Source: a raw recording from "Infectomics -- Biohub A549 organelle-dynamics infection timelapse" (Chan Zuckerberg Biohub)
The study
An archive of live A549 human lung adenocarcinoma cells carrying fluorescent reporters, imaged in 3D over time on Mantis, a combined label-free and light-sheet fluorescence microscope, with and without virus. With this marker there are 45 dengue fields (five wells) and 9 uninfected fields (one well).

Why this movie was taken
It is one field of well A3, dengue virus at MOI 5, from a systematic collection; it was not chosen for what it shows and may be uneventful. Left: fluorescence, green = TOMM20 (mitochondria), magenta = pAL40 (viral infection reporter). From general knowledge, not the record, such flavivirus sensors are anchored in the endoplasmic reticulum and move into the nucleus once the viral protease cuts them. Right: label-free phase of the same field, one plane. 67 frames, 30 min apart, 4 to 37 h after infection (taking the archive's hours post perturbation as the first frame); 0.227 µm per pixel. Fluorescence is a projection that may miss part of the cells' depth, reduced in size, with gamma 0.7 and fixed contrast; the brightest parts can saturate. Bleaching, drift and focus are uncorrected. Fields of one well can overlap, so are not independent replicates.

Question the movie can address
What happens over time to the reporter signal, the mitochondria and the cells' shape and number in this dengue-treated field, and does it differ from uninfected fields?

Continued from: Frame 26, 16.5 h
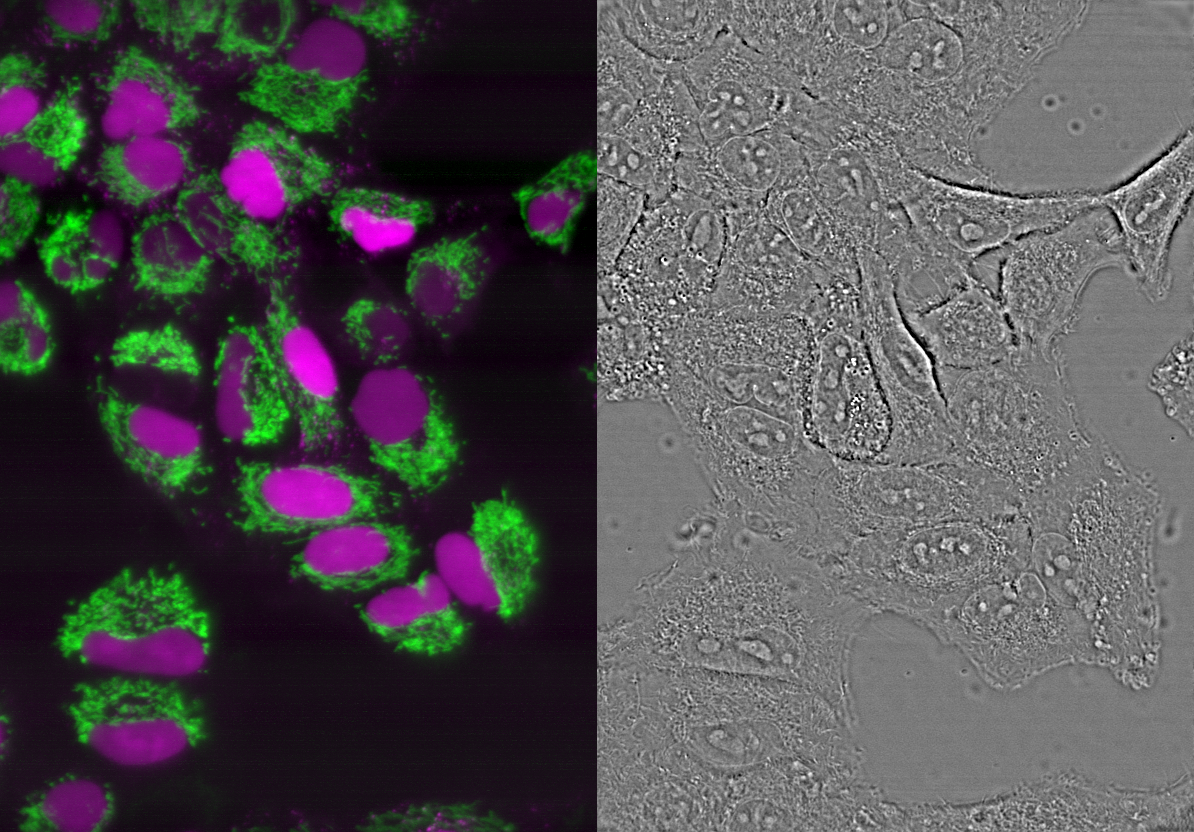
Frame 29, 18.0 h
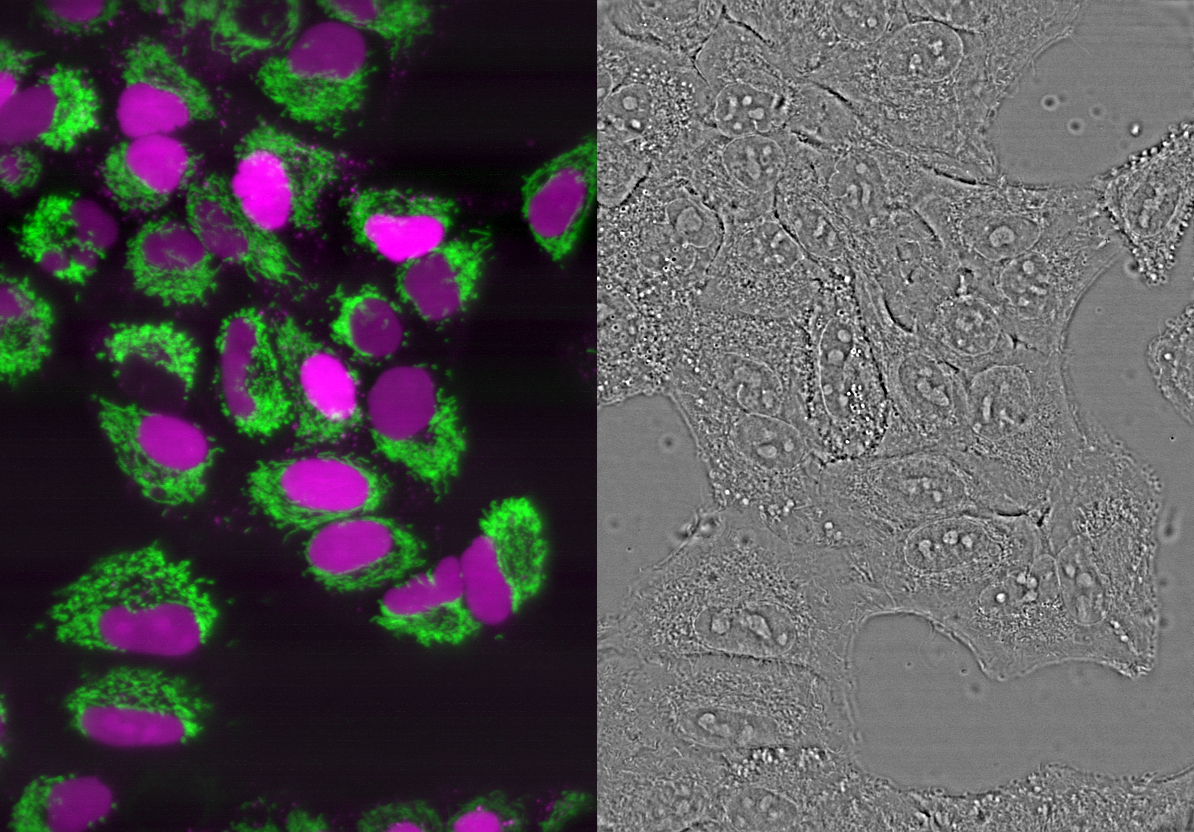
The daughters of the 16.5 h division settle back into interphase, and their nuclei refill with reporter gradually. Both nuclei go from dim to moderate by 18.0 h as nucleoli reappear and mitochondria wrap more of each nucleus. My remark that a weakly loaded parent does not yield bright daughters was therefore premature: import continues after the envelope re-forms, and new cleavage may add to it.

As these daughters spread, the taut arc relaxes. The slender cell's nucleus shortens to an oval and the folded nucleus above broadens, both still intensely filled, which supports mechanical stress as one cause of the earlier shapes.

At the lower field edge, a cell rounds at 17.0 h with reporter dispersed, and two reporter-filled nuclei sit there by 18.0 h, probably its daughters, though the edge cuts them off. Two touching nuclei in the upper island also brighten; one descends from the 10.0 h division and the other from the 11.0 h division, so they are filling 7–8 h after mitosis, well into interphase. The cell with a mitochondrial crescent keeps a nearly dark nucleus, so the response remains uneven. Interphase mitochondria stay threadlike.

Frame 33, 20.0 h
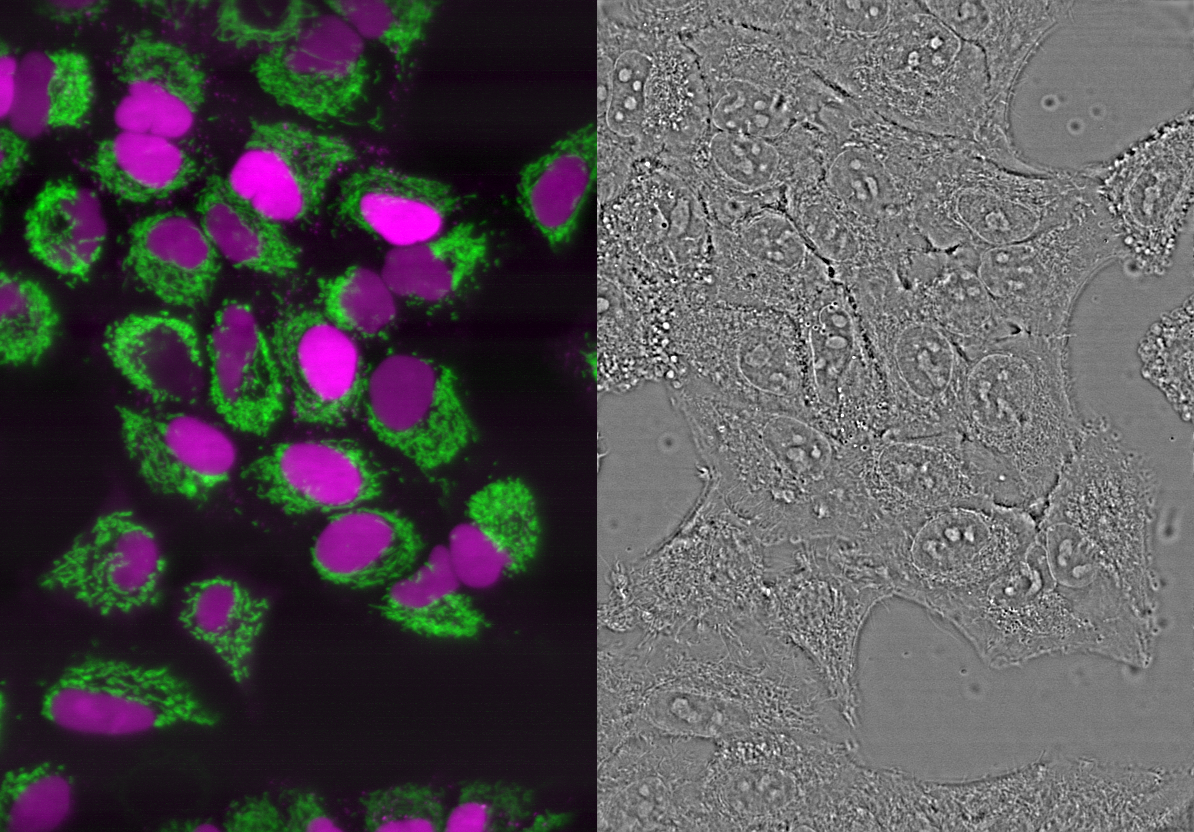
The large lower cell with the indented, reporter-filled nucleus divides, so neither its nuclear reporter nor its nuclear shape marks an exit from the cell cycle. It is still spread at 19.0 h with a deeper nuclear notch, is round on retraction fibres at 19.5 h with reporter dispersed and mitochondria in short pieces, and is two flattening daughters by 20.0 h. Both daughter nuclei already stand out above their cytoplasm, consistent with rapid import of soluble, probably cleaved, reporter. In other cells, dynein pulling at the centrosomes dents the nucleus in prophase, which may explain the late deepening.

In the island, the intensely filled, indented nucleus toward the open edge becomes a smooth oval by 19.0 h without losing reporter. Such reversibility fits changing forces better than a lasting replication compartment.

The cell with the mitochondrial crescent now has mitochondria most of the way around its nucleus, which stays nearly dark. Repositioning of its organelles is therefore not accompanied by visible sensor release. Mitochondria in interphase cells remain threadlike.

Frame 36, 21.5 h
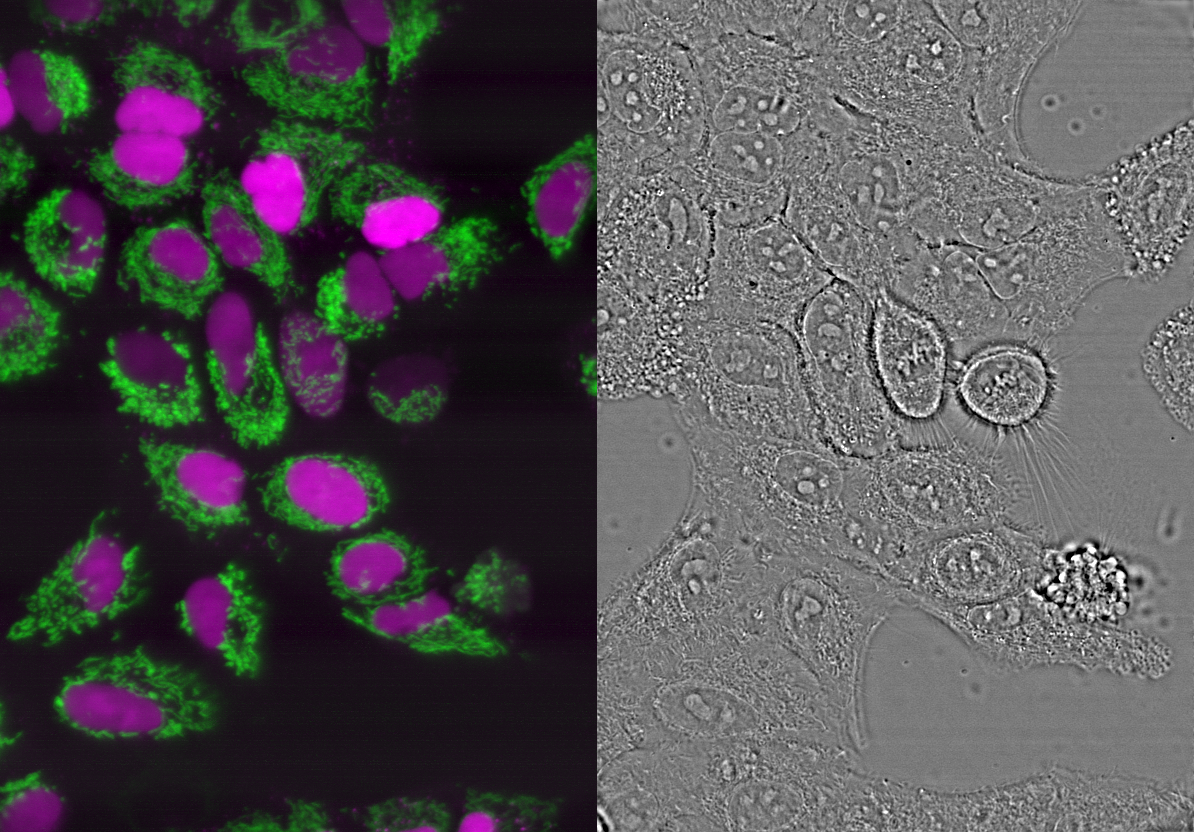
Cell death now joins division in this field, in the first clear case so far. The spread cell at the island's lower open corner still has an intact, moderately reporter-filled nucleus at 20.5 h. By 21.0 h it is a mass of blebs with its reporter in small lumps, and by 21.5 h it is a compact cluster whose reporter and TOMM20 are fading. Violent blebbing with apparent nuclear fragmentation suggests apoptosis, followed by membrane leakage. Dengue can trigger apoptosis, but more strongly filled cells survive, so reporter level did not predict this death.

Two neighbours above, including an intensely filled cell, round between 21.0 and 21.5 h. Its nuclear reporter disperses through the cell among short, scattered mitochondria, and both show dark central material resembling chromosomes. Mitosis is likely, especially in the filled cell; its partner needs a visible split to exclude early death.

The mitochondrial-crescent cell's nucleus, nearly dark at 20.0 h, gains modest reporter, perhaps delayed sensor release.

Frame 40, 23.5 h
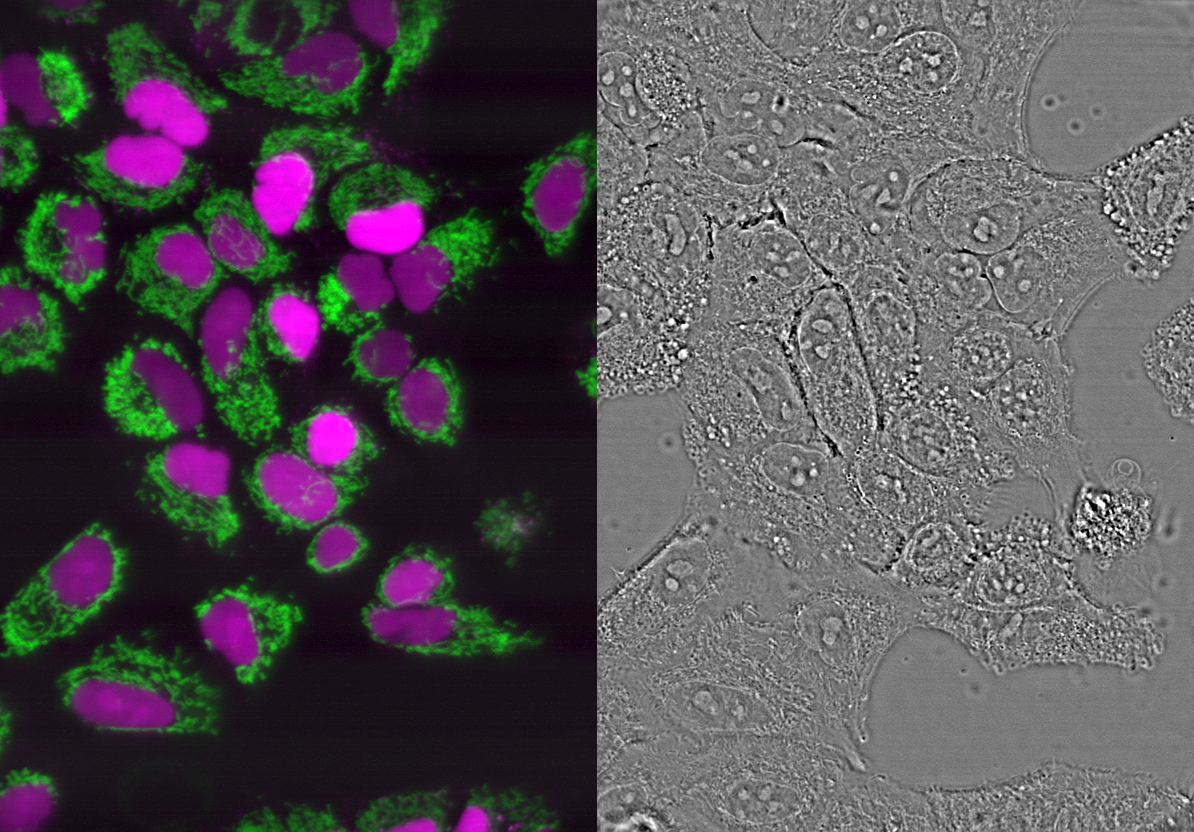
Three divisions now show how reporter returns to nuclei after mitosis. The intensely filled cell that rounded by 21.5 h splits by 22.0 h, its reporter already gathering into two compact, chromatin-sized masses, and both daughters have intense nuclei at 22.5 h. Its weakly filled partner stays round until 22.5 h, and its daughters' nuclei are dim at 23.0 h and moderate at 23.5 h; this visible split excludes the early death I considered. A moderately filled cell beside the corpse rounds by 22.0 h and divides by 23.0 h into moderately filled daughters.

Daughter brightness thus broadly follows the parent's soluble pool, probably re-imported as envelopes re-form. Concentration into small nuclei could explain the jump without new cleavage, so reporter intensity just after mitosis should not be read as viral activity.

Short, scattered mitochondria again surround the daughters' nuclei. The dead cell remains attached while its TOMM20 fades, and the undivided crescent cell's nucleus brightens slightly further.

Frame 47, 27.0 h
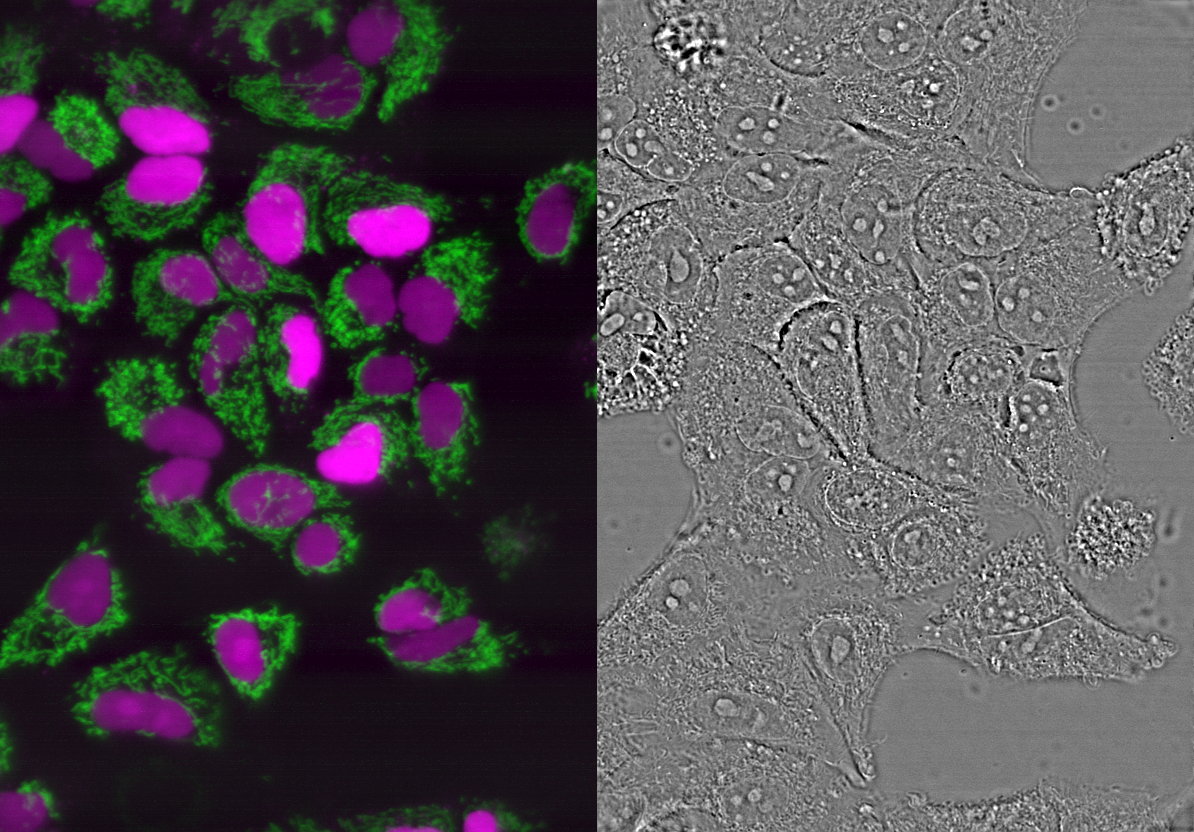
The island enters a quieter phase: no visible cell rounds or splits, and the recent daughters spread and keep the reporter they inherited. The two intensely filled sisters stay intense for over four hours after their division as their nuclei elongate, become indented or turn angular. Their weakly filled neighbours remain moderate. Such lasting differences suggest that these cells retain their soluble pool, without a rapid new burst of sensor release.

Death continues at the margins. A blebbing mass without visible reporter or TOMM20 appears at the upper edge by 24.5 h and is a compact cluster by 27.0 h, so it is probably an unlabelled or emptied corpse. A round body at the lower edge, there since about 22 h, has become lumpy without respreading.

Organelles rearrange within interphase cells. The crescent cell's nucleus slides out of its mitochondrial mass against a neighbouring nucleus, without its reporter brightening much. At the field edge, a cell with droplets develops large vacuoles, its mitochondria confined to strands between dark spaces. This could be stress, swollen endosomes or infection. Another droplet-bearing cell at the opposite edge becomes coarsely vacuolated around 25–26 h but looks flatter again by 27.0 h, so vacuolation need not commit a cell to death.

The upper folded nucleus smooths out while remaining filled, again favouring reversible mechanical forces. Mitochondria in most spread cells stay threadlike.

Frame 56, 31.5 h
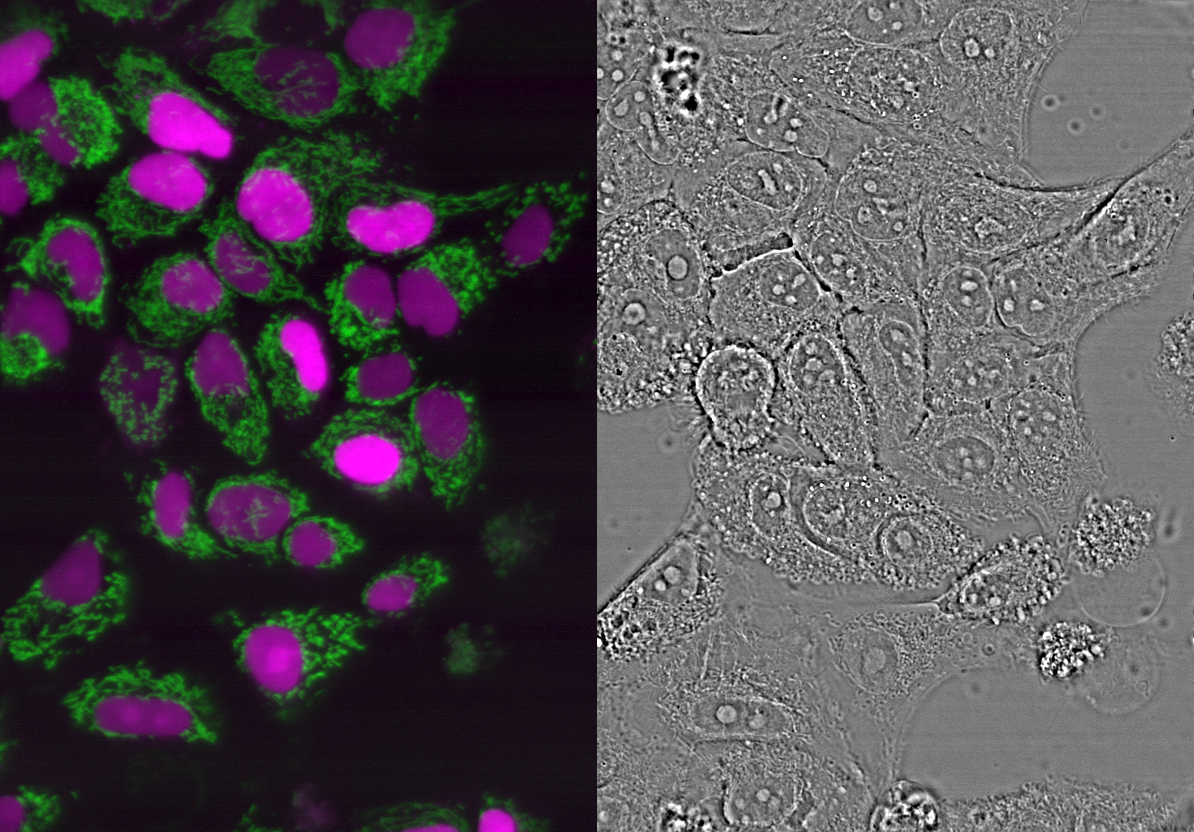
Death returns to the island's border, and it separates two cells that lie side by side. Below the earlier corpse, a daughter of the 23.0 h division and its touching neighbour draw in to a granular mass by 28.0 h. The neighbour becomes a blebbing cluster by 28.5 h, with a bleb full of reporter that swells into a thin balloon by 30.0 h as the reporter fades, before its remaining TOMM20. That order fits apoptosis followed by membrane leakage, with soluble reporter escaping first. The other cell stays small and granular but keeps its filled nucleus and mitochondria. Both had similar, moderate reporter, so its level again did not predict fate. A further blebbing mass appears at the lower field edge by 30.0 h.

Vacuolation now comes and goes in several living cells. Two large lower cells fill with coarse vacuoles between 28.0 and 30.5 h, their mitochondria stretched into strands between the dark spaces, and a third follows at 30.0–31.0 h; the first is smooth again by 31.5 h, as is the cell at the field edge that vacuolated earlier. The droplet-bearing cell opposite spreads against the island. Such reversible swelling could reflect infection, endosomal stress or late culture, and did not kill these cells.

At the island's left edge, the cell with the displaced nucleus rounds by 31.0 h. Its reporter disperses and its mitochondria become short pieces. Mitosis is likely, but its irregular outline at 31.5 h leaves early death possible. Intensely filled nuclei elsewhere persist.

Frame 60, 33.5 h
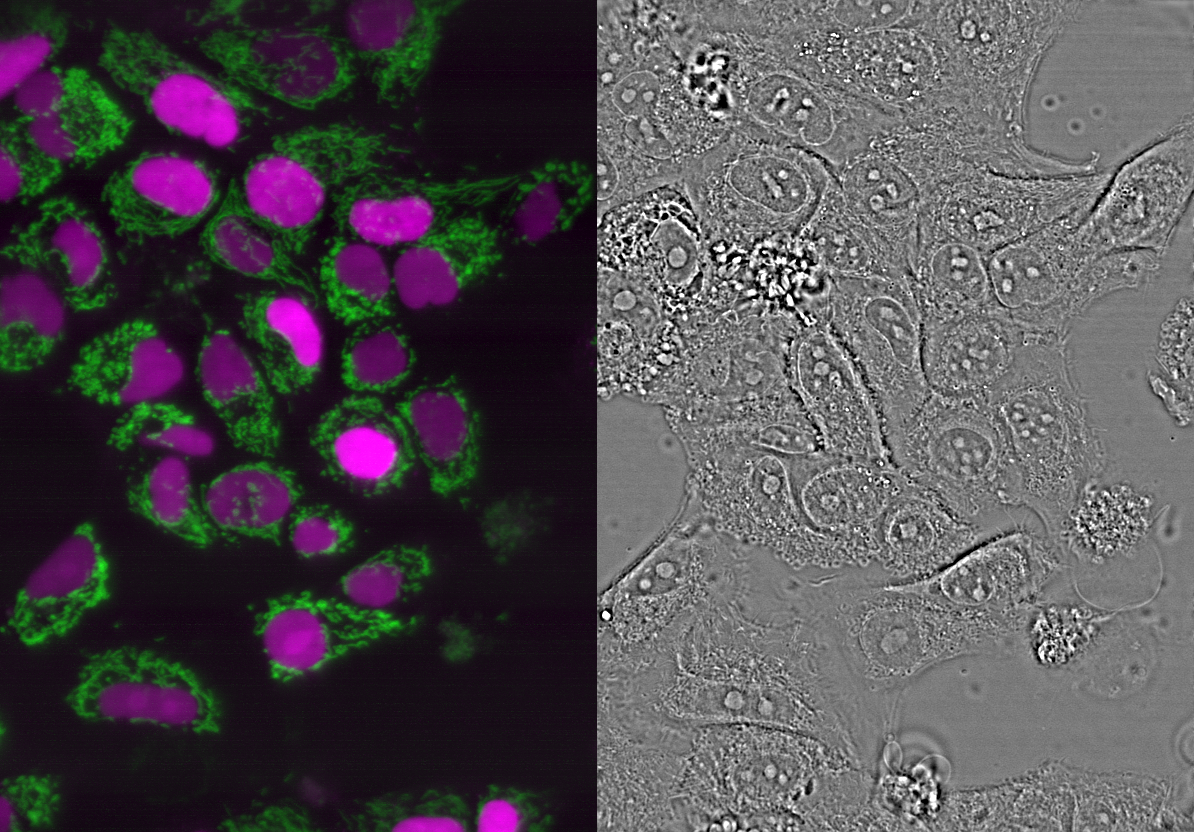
Death now strikes inside the island, quickly and without a rounded mitotic phase, while an edge neighbour completes division. At 32.5 h the dying cell still has threadlike mitochondria and a moderately reporter-filled nucleus, although its borders already show gaps. By 33.0 h it is a cluster of blebs with no nuclear reporter and dim, punctate TOMM20, which has almost vanished at 33.5 h. This again fits apoptosis followed by rapid membrane leakage, or a lytic death too fast to resolve. Intensely filled neighbours survive, so reporter level still fails to predict fate.

The rounded cell at the left edge splits by 32.0 h, excluding the early death I considered. Both daughters' nuclei have already refilled moderately, and their short mitochondria gather to one side as they spread.

The small granular survivor below flattens into a smooth, spread cell, so its earlier contraction was reversible. Beside the new corpse, an edge cell develops large perinuclear vacuoles that push its mitochondria apart. The cause could be stress or infection.

